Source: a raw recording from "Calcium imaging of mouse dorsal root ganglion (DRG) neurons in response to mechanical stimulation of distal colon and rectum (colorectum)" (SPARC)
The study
The authors image whole DRGs ex vivo, still connected to the colorectum, while stimulating it mechanically (distension, mucosal shear) and then chemically, to characterise colorectal sensory neurons and map them across ganglia.

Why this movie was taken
It is one of many routine recordings, not chosen for what it shows and possibly uneventful. It shows the L2 DRG of a female mouse, 18.5 weeks, zymosan group. The stimulus, read from the file name, is fluid flow along the colorectal lining (mucosal shear); onset times are not recorded. "Lyr2" is not explained. VGLUT2 sensory neurons express GCaMP6f (brighter when calcium rises); only a small share of a ganglion's neurons serve the colon. Widefield. Top: fluorescence as deposited, reduced in size. Bottom: same field, aligned, each spot's rise over its baseline relative to its surroundings (black none, white 4%), lightly smoothed. The bottom panel hides field-wide changes; focus shifts, movement or debris can light it up, and rings or crescents when tissue shifts are probably dust. 175 frames over about 35 s (timed from this mouse's other recordings), one in 12 kept, so brief events can be missed. Scale unknown.

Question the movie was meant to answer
Do any neurons in this ganglion change their calcium signal during mucosal shear, and if so where and when?

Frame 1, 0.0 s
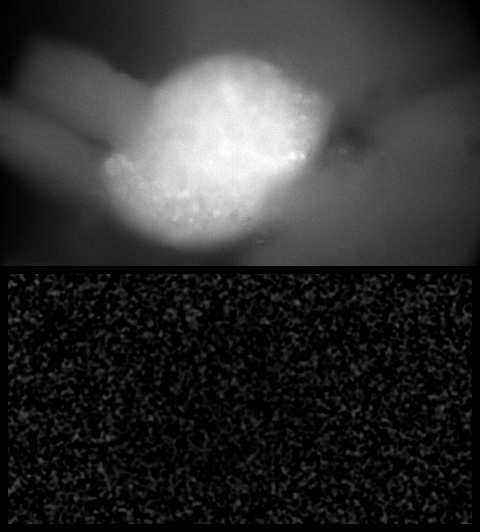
The L2 ganglion holds the cell bodies of sensory neurons, each with one axon that splits, sending a branch to the periphery and another to the spinal cord. The few that serve the colon reach it, at this level, mostly through the lumbar splanchnic nerves. When flow drags on the lining, mechanically gated channels in their endings should depolarise them. Spikes then travel to the ganglion and invade the soma, where voltage-gated calcium channels open and GCaMP6f brightens, so the soma reports firing that began in the gut. The experiment asks which somata respond to shear. In other work, intracolonic zymosan sensitises colonic afferents, so responses here could be enhanced, though one recording cannot test that.

The ganglion is bright because VGLUT2 neurons are densely packed and carry resting GCaMP6f fluorescence. Single somata stand out along its margins, while those in the centre blur together in widefield. The dimmer trunks joining it are probably root or nerve, containing axons rather than somata. A few marginal cells are brighter than their neighbours, which may reflect more indicator, higher resting calcium or better focus, not necessarily firing. The change map shows only fine noise inside and outside the ganglion, so no neuron is visibly responding yet; whether shear has started is unknown.

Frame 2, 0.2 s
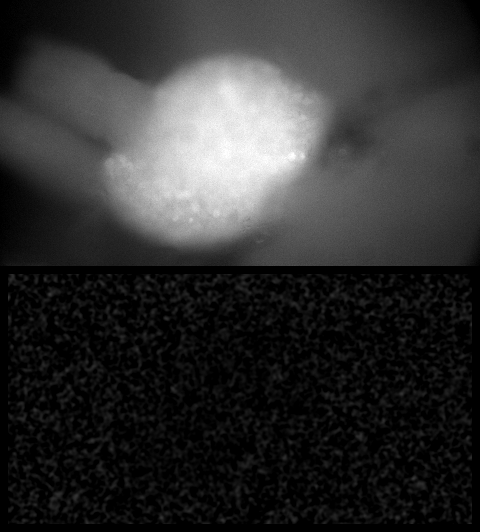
The ganglion's neurons stay at resting calcium over this fifth of a second. No soma stands out in the change map, which holds only grain, slightly fainter than before and no stronger over the ganglion than over the tissue around it. GCaMP6f typically rises within tens to a few hundred milliseconds of a spike burst, so a strongly driven cell could already have begun to brighten. A single spike, though, may add too little calcium to show above this noise, particularly in the crowded centre, where light from neighbouring cells dilutes any one cell's change.

The bright cells along the margin keep the same brightness, which fits a standing difference in indicator, resting calcium or focus, although steady firing would also look constant over so short a time. Either shear has not begun, or it has not yet recruited a detectable neuron here.

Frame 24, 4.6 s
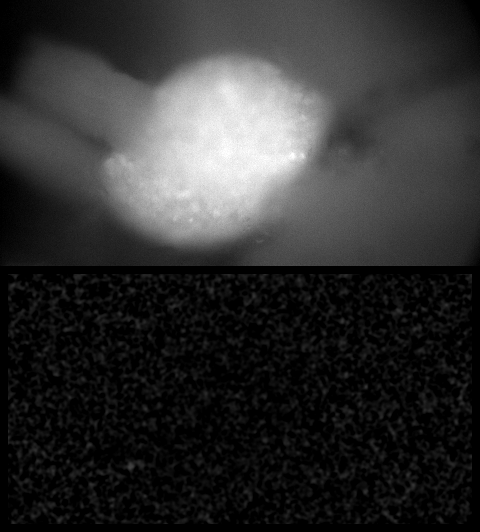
The ganglion's neurons remain near resting calcium for these four seconds, with no soma showing a sustained GCaMP6f rise. One faint patch appears in the change map at 4.6 s, on the ganglion's margin by the nerve trunks, where individual somata can be resolved. It was absent at 3.8 s, and a similar fleck outside the ganglion at 3.2 s came and went, so a single appearance does not separate it from noise. If a neuron there has begun firing, calcium entering with each spike should add up faster than it is cleared, and the patch should grow or persist at soma size over the next frames.

The standing bright marginal cells still hold their brightness, making bursts with long pauses less likely, although steady firing remains possible. Shear may not have started, or any colonic neurons here may be below threshold or hidden in the blurred centre.

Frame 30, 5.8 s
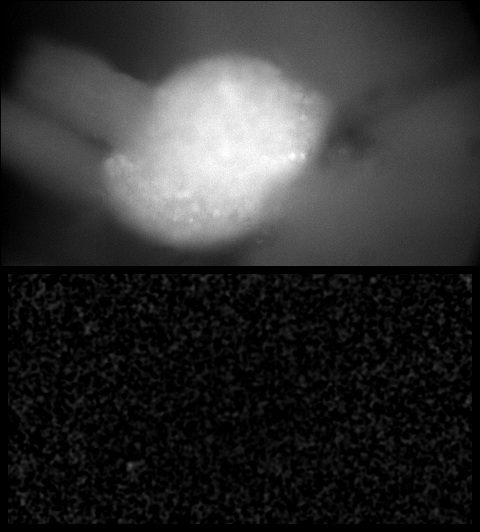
One soma on the ganglion's margin near the nerve trunks has probably undergone two small, brief calcium rises. The patch from 4.6 s stays in place at soma size. In the fluorescence it is already up about 2% at 4.6 s, falls back to about 0.6% by 5.0 s, then climbs to nearly 3% at 5.4 s and is down to 0.8% at 5.8 s. That persistence argues against noise. A partial fall followed by a larger rise fits two spikes or short groups of spikes, since clearance alone could not raise the signal again. In other work on colorectal neurons imaged this way, a single spike lifted GCaMP6f by more than 3%, and spikes up to 4 per second were resolved [PMC6513768], so only a few spikes are needed here. Light from out-of-focus neighbours probably dilutes the change.

Movement is an unlikely cause: the ganglion shifts by only a small fraction of a soma, this site is insensitive to such shifts, and no ring or crescent appears. Weaker flecks over the trunk are less stable and do not look like somata. Without a shear onset time, this cell could be a colonic afferent or be firing spontaneously; its neighbours remain near baseline.

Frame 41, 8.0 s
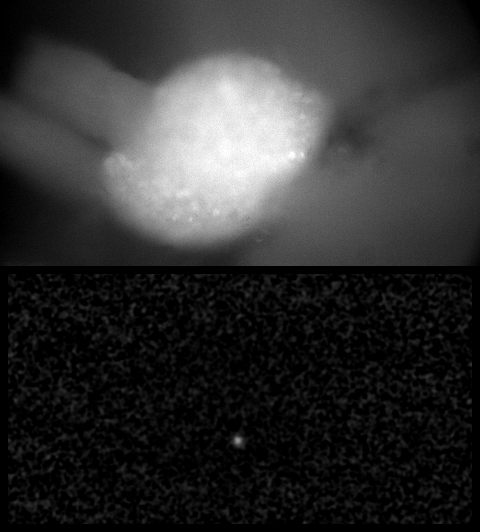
A second, much clearer neuron has probably just begun to fire. A round, soma-sized GCaMP6f rise appears in the blurred interior of the ganglion, several soma widths in from its edge. It is absent or lost in grain at 7.6 s, is up about 1.4% at 7.8 s and 2.7% at 8.0 s. A rise within about 0.4 s fits spikes opening somatic calcium channels faster than pumps and buffers can clear the calcium. The cell lies where somata blur together, so its true change is probably larger than shown, diluted by light from neighbours.

The compact shape, without ring or crescent, and the quiet surroundings argue against tissue shift, though so short a rise cannot exclude debris; a neuron should stay in place. The earlier marginal soma is back in the noise by 6.2 s, consistent with a small, brief response. Two cells active in turn could reflect shear reaching different receptive fields, or spontaneous firing; without an onset time, neither is favoured.

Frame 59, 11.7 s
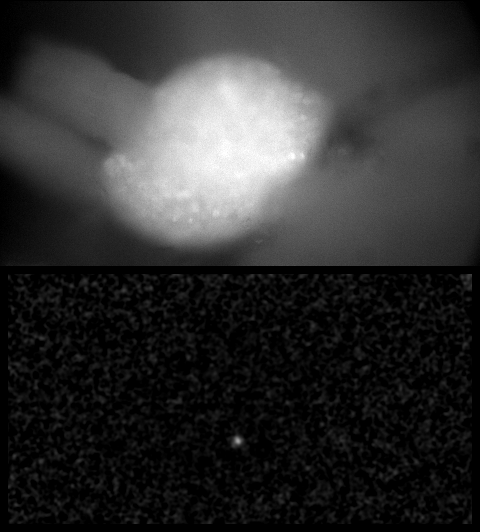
The second neuron keeps firing rather than producing one isolated burst. Its GCaMP6f rise stays at the same place and soma size for almost four seconds, but its height keeps changing. It first peaks at 8.2 to 8.5 s at about 3%, holds a plateau above 2%, drops to about 1.2% at 10.1 s, then climbs to its highest level, nearly 4%, at 10.9 s, dips again and partly recovers by 11.7 s. Clearance alone can only lower the signal, so each recovery probably needs fresh calcium entry from further spikes. The incomplete dips suggest that firing slowed or paused too briefly for pumps and buffers to restore resting calcium. The fall from 2.7% to 1.5% within about 0.2 s also shows that this soma's signal can drop quickly.

The fixed position weakens the debris explanation raised at 8.0 s, and shifts of the ganglion are too small to account for the rise. No other soma rises above the grain, including the earlier marginal one. Such lone, repeated activity could come from a slowly adapting colonic afferent under continuing or pulsing flow, but spontaneous firing would look the same without a shear onset time.

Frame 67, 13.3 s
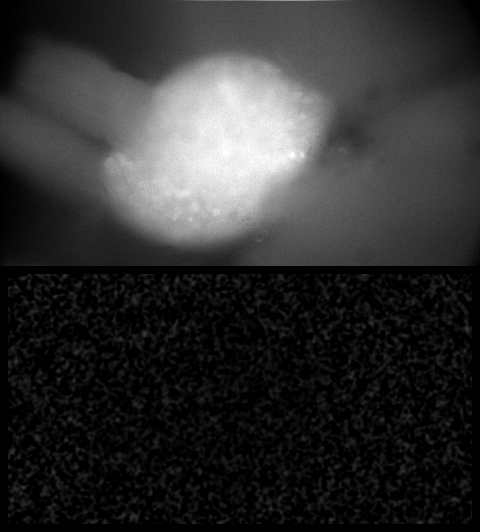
The second neuron's calcium returns to rest, as expected if its firing stops. Its GCaMP6f rise falls stepwise from 2.7% at 11.7 s to 2.0% at 11.9 s and 0.9% at 12.1 s, then leaves a small tail that reaches baseline at about 12.7 s. Pumps and buffers therefore bring the signal down over about a second. The steepest part is no faster than the dip this cell showed near 10 s, while it was still active. Falls this quick suit GCaMP6f in these neurons: in other work on colorectal ganglia, transients from separate spikes stayed distinct at up to 4 per second [PMC6513768]. A soma firing a few spikes each second, rather than one loaded by a dense burst, would clear in this way.

Debris leaving the spot or a focus change could also end a signal, but the soma size, fixed place and trailing decline make a neuron the better reading.

No other soma takes over, so no recruitment is visible now, whether or not flow continues.

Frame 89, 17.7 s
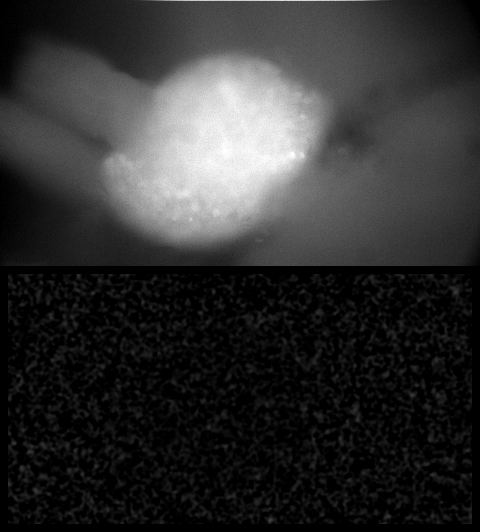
The ganglion's neurons stay near resting calcium for these four seconds. Neither the second neuron nor the earlier marginal soma brightens again, and no new cell rises above the grain, which is as fine over the ganglion as outside it. The marginal somata also keep their standing brightness, and the ganglion as a whole does not brighten, so no broad response is hidden by a map that shows only local change.

This silence narrows the readings of the second neuron's signal. It has not resumed the repeated activity seen from 8 to 12 s, so a slowly adapting colonic afferent under steady flow now looks less likely. Flow may have stopped, its ending may have adapted, or a spontaneous bout may have ended.

Sparse spikes could still go unseen, especially in the blurred centre and between the kept frames, so the ganglion is quiet only at this detection limit.

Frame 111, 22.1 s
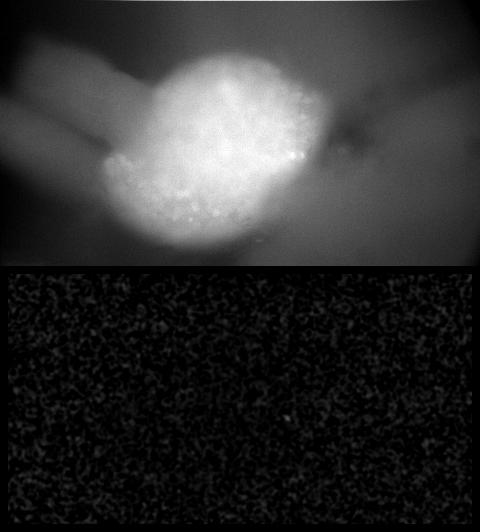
Two nearby neurons probably fire in turn, beside the standing bright cells on the side away from the nerve trunks. The first GCaMP6f rise begins at 17.9 s and has two peaks, at 18.3 and 19.7 s, each nearly 3%. Between them it falls to under 1% at 18.7 s, so the second peak probably needs fresh calcium entry from a second group of spikes. It then sinks over about a second, plausible for clearance once firing stops. As it fades, a weaker rise of 1 to 2% emerges two to three soma widths deeper in the ganglion, is strongest at 21.3 s and persists to 22.1 s. Both spots are faintly present at 20.7 s, which fits two cells better than one drifting particle.

Neither is the neuron active from 8 to 12 s, which lies many soma widths away in the interior and stays quiet. The two cells need not serve the same part of the colon, so flow could recruit both, or both could fire spontaneously.

The weaker rise lies by a bright cell, where movement could mimic a change, but the ganglion barely moves here and its sharpness holds steady, so firing is the better reading.

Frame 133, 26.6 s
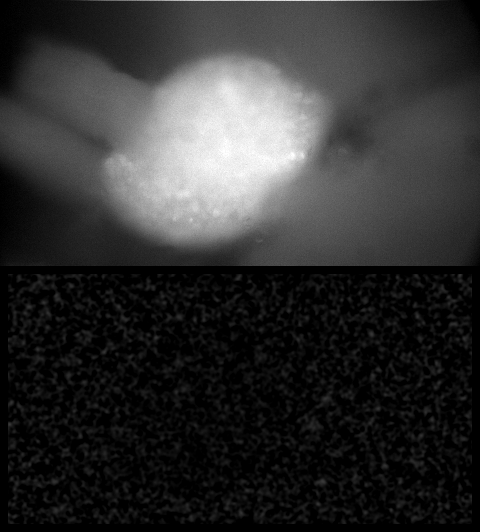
The interior neuron that fired from 8 to 12 s probably fires again briefly, while the deeper of the two nearby cells ends its activity. At 23.1 s a soma-sized GCaMP6f rise returns at the interior cell's exact place, up nearly 2%; it is still visible at 23.3 s and lost in the grain by 23.5 s. Its return to one fixed position supports a neuron over passing debris, and one spike or a few could produce so short a rise.

The deeper nearby cell stays weakly active until then. Its signal has a further peak at 22.9 s, then fades by about 23.5 s as pumps and buffers clear the calcium. The two rises overlap at about 23 s, but the cells lie several soma widths apart, so this could be a shared flow event or chance.

No soma answers over the next three seconds. At 26.6 s only a faint, irregular streak lies along the margin away from the nerve trunks; it is barely above the grain and not soma-shaped, so noise is likelier than firing. The activity so far is sparse and brief, which fits either a few transient shear-sensitive afferents or occasional spontaneous firing.

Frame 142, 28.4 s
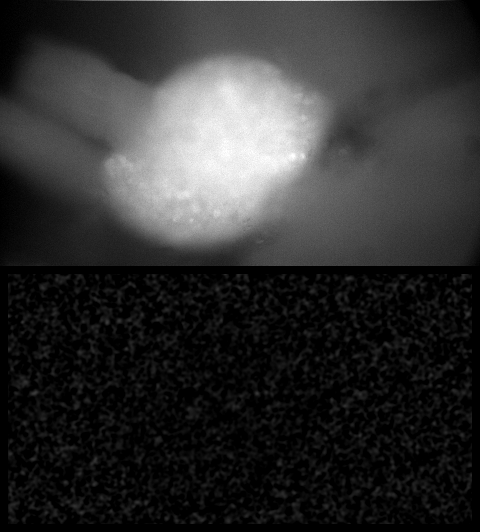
The ganglion's neurons stay near resting calcium for these two seconds. No soma shows a GCaMP6f rise that lasts from frame to frame, and neither the two nearby cells, the interior neuron nor the earlier marginal one near the nerve trunks brightens again. The faint streak along the far margin is gone by 27.0 s, which supports noise over firing. The ganglion makes a small sideways jump at 27.8 s, a fraction of a soma, without lighting up any cell.

The quiet has now lasted about five seconds, so any firing by these cells is either paused or too sparse for its calcium to build up above the grain. A rapidly adapting afferent would fall silent like this even if flow continued, as would any afferent after flow stopped or a neuron between spontaneous bouts. Silence therefore cannot separate these readings without the shear times, and single spikes in the blurred centre could still be missed.

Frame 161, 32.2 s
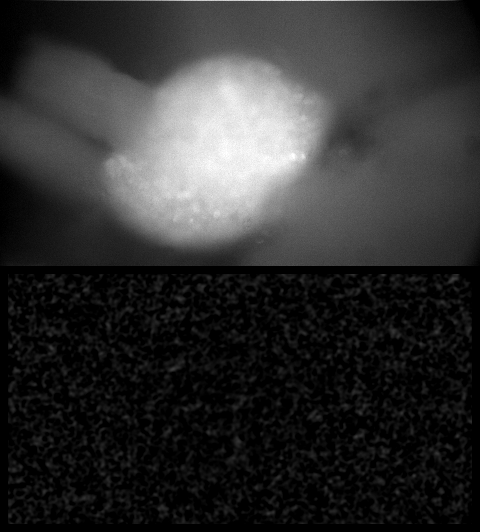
Two separate spots on the side away from the nerve trunks rise briefly, ending the quiet; both are probably neurons. The one at the ganglion's very edge, beside the standing bright cells, climbs from about 29.0 s, peaks near 3% at 29.8 to 30.0 s and is weaker by 30.4 s. The second lies about seven soma widths away, further up among the resolved somata, and lags it by about half a second, peaking at only 1.5% at 30.2 to 30.4 s. Both are faint by 31.0 s. The quick rise and roughly one-second decline fit short spike bursts followed by calcium clearance.

The edge spot is broader and fuzzier than the others and keeps some extra brightness afterwards, so a blurred cell or a slow change at that edge is possible; the small jump at 27.8 s should have dimmed it, not brightened it. Neither spot matches the two cells active around 20 s, although the edge one is only about two soma widths from the first of them. Their near-coincidence could reflect a flow pulse or chance.

A weak, flickering rise of about 1% in the interior near 31 to 32 s is at the limit of detection and cannot be called firing.

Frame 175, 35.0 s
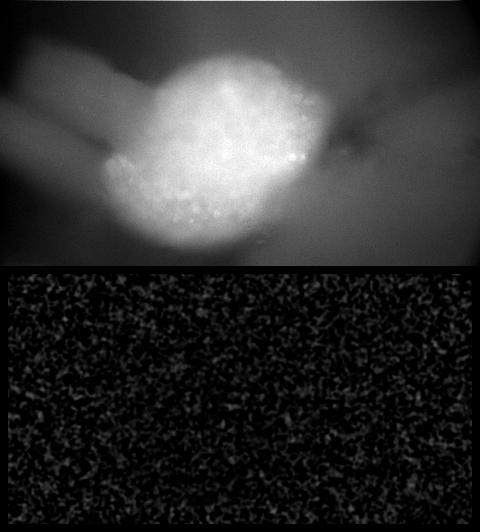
A new neuron probably fires briefly among the resolved somata of the lower margin, between the nerve trunks and the far side, while a cell active earlier fires again. The new GCaMP6f rise is absent at 32.8 s, appears at 33.0 s, peaks near 3% at 33.4 s and is lost by 34.0 s. This compact rise and fall within a second fits one spike or a short burst, at a speed GCaMP6f can follow in these neurons. Debris remains possible, since the rise occurs only once.

The other rise, just inside the standing bright cells, lies at the same place as the deeper of the two cells active from about 21 to 23 s, so that cell has probably resumed firing rather than the edge cell of 30 s. It begins by about 33.4 s, is strongest at 33.8 s, fades at about 34.4 s and flickers faintly at 34.8 s. Their near-shared onset fits a common flow pulse or chance; their different endings argue for separate cells.

By 35.0 s no soma stands out; the stronger grain also covers tissue outside the ganglion, so it is not neuronal. The recording ends with a few sparse, brief candidate responses, none attributable to shear without onset times.

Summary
DRG neurons carry signals from the gut to the spinal cord. Shear should open mechanically gated channels in colonic endings, and the resulting spikes invade the soma, open its calcium channels and brighten GCaMP6f. Pumps and buffers then clear the calcium.

Most of this ganglion stayed near resting calcium throughout, apart from seven soma-sized spots that rose by about 1.5 to 4%. A soma on the margin near the nerve trunks rose twice between 4.6 and 5.8 s. The clearest neuron, in the blurred interior, was active from 7.8 to about 12.3 s, with its highest peak at 10.9 s, declined over about a second, and rose again briefly at 23.1 s. Beside the standing bright cells, one spot rose from 17.9 to 20.5 s with two peaks, and a second, deeper spot from about 20.7 to 23.3 s. Two other spots on that side peaked near 29.9 and 30.3 s. At 33.0 to 33.8 s a new spot rose among the resolved lower somata, and the deeper cell of 21 to 23 s rose again, fading at about 34.4 s. Short groups of spikes would explain these rises. Movement was too small to explain most of them, though the broad spot at the edge near 30 s is less certain.

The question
The movie answers this partly. A few neurons probably changed their calcium signal, at scattered sites and times. The strongest evidence is the compact, fixed rise at 7.8 to 12.3 s, which returned at 23.1 s, and the cell beside the standing bright cells that was active both near 21 to 23 s and near 34 s. Three of the seven positions also lit up in other recordings of this ganglion, which supports neurons over debris. Whether shear caused any of this cannot be answered: onset times are missing, and no stimulus-free recording was available for comparison. Single spikes and weak responses in the blurred centre could also be hidden.

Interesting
1. The same positions are active under different stimuli. The marginal cell near the trunks rose in a later, probable distension recording, the interior neuron in an earlier one, and the deeper cell beside the bright somata strongly in that earlier one and in another shear recording. In other work on ganglia lower down, muscular-mucosal afferents answer both distension and shear, and mucosal ones only shear [PMC6513768]; these cells could be dual responders, or fire spontaneously in any recording. Confidence is high that they are recurring sources, low that the gut drives them. Logged stimulus times, stimulus-free recordings and cutting the colonic nerves would separate these.

2. Two spots near 30 s, and two near 33 s, were active almost together. They could share a flow pulse, coincide by chance, or be influenced by coupled satellite glia, whose gap-junction coupling increases in colonic inflammation [PMC4602093]. Confidence is low, since the members of each pair lie many soma widths apart. Full-rate traces, colonic retrograde labelling and a gap-junction blocker would test it.

3. Some marginal somata stayed brighter than their neighbours throughout. They could hold more indicator or higher resting calcium, or simply lie in better focus. The standing difference is clear but its cause is unknown. Optical sectioning, a co-expressed calcium-insensitive reference, and blocking spikes with lidocaine would distinguish these; lidocaine on the nerve has revealed steady spontaneous firing in other ganglia [PMC11017743].

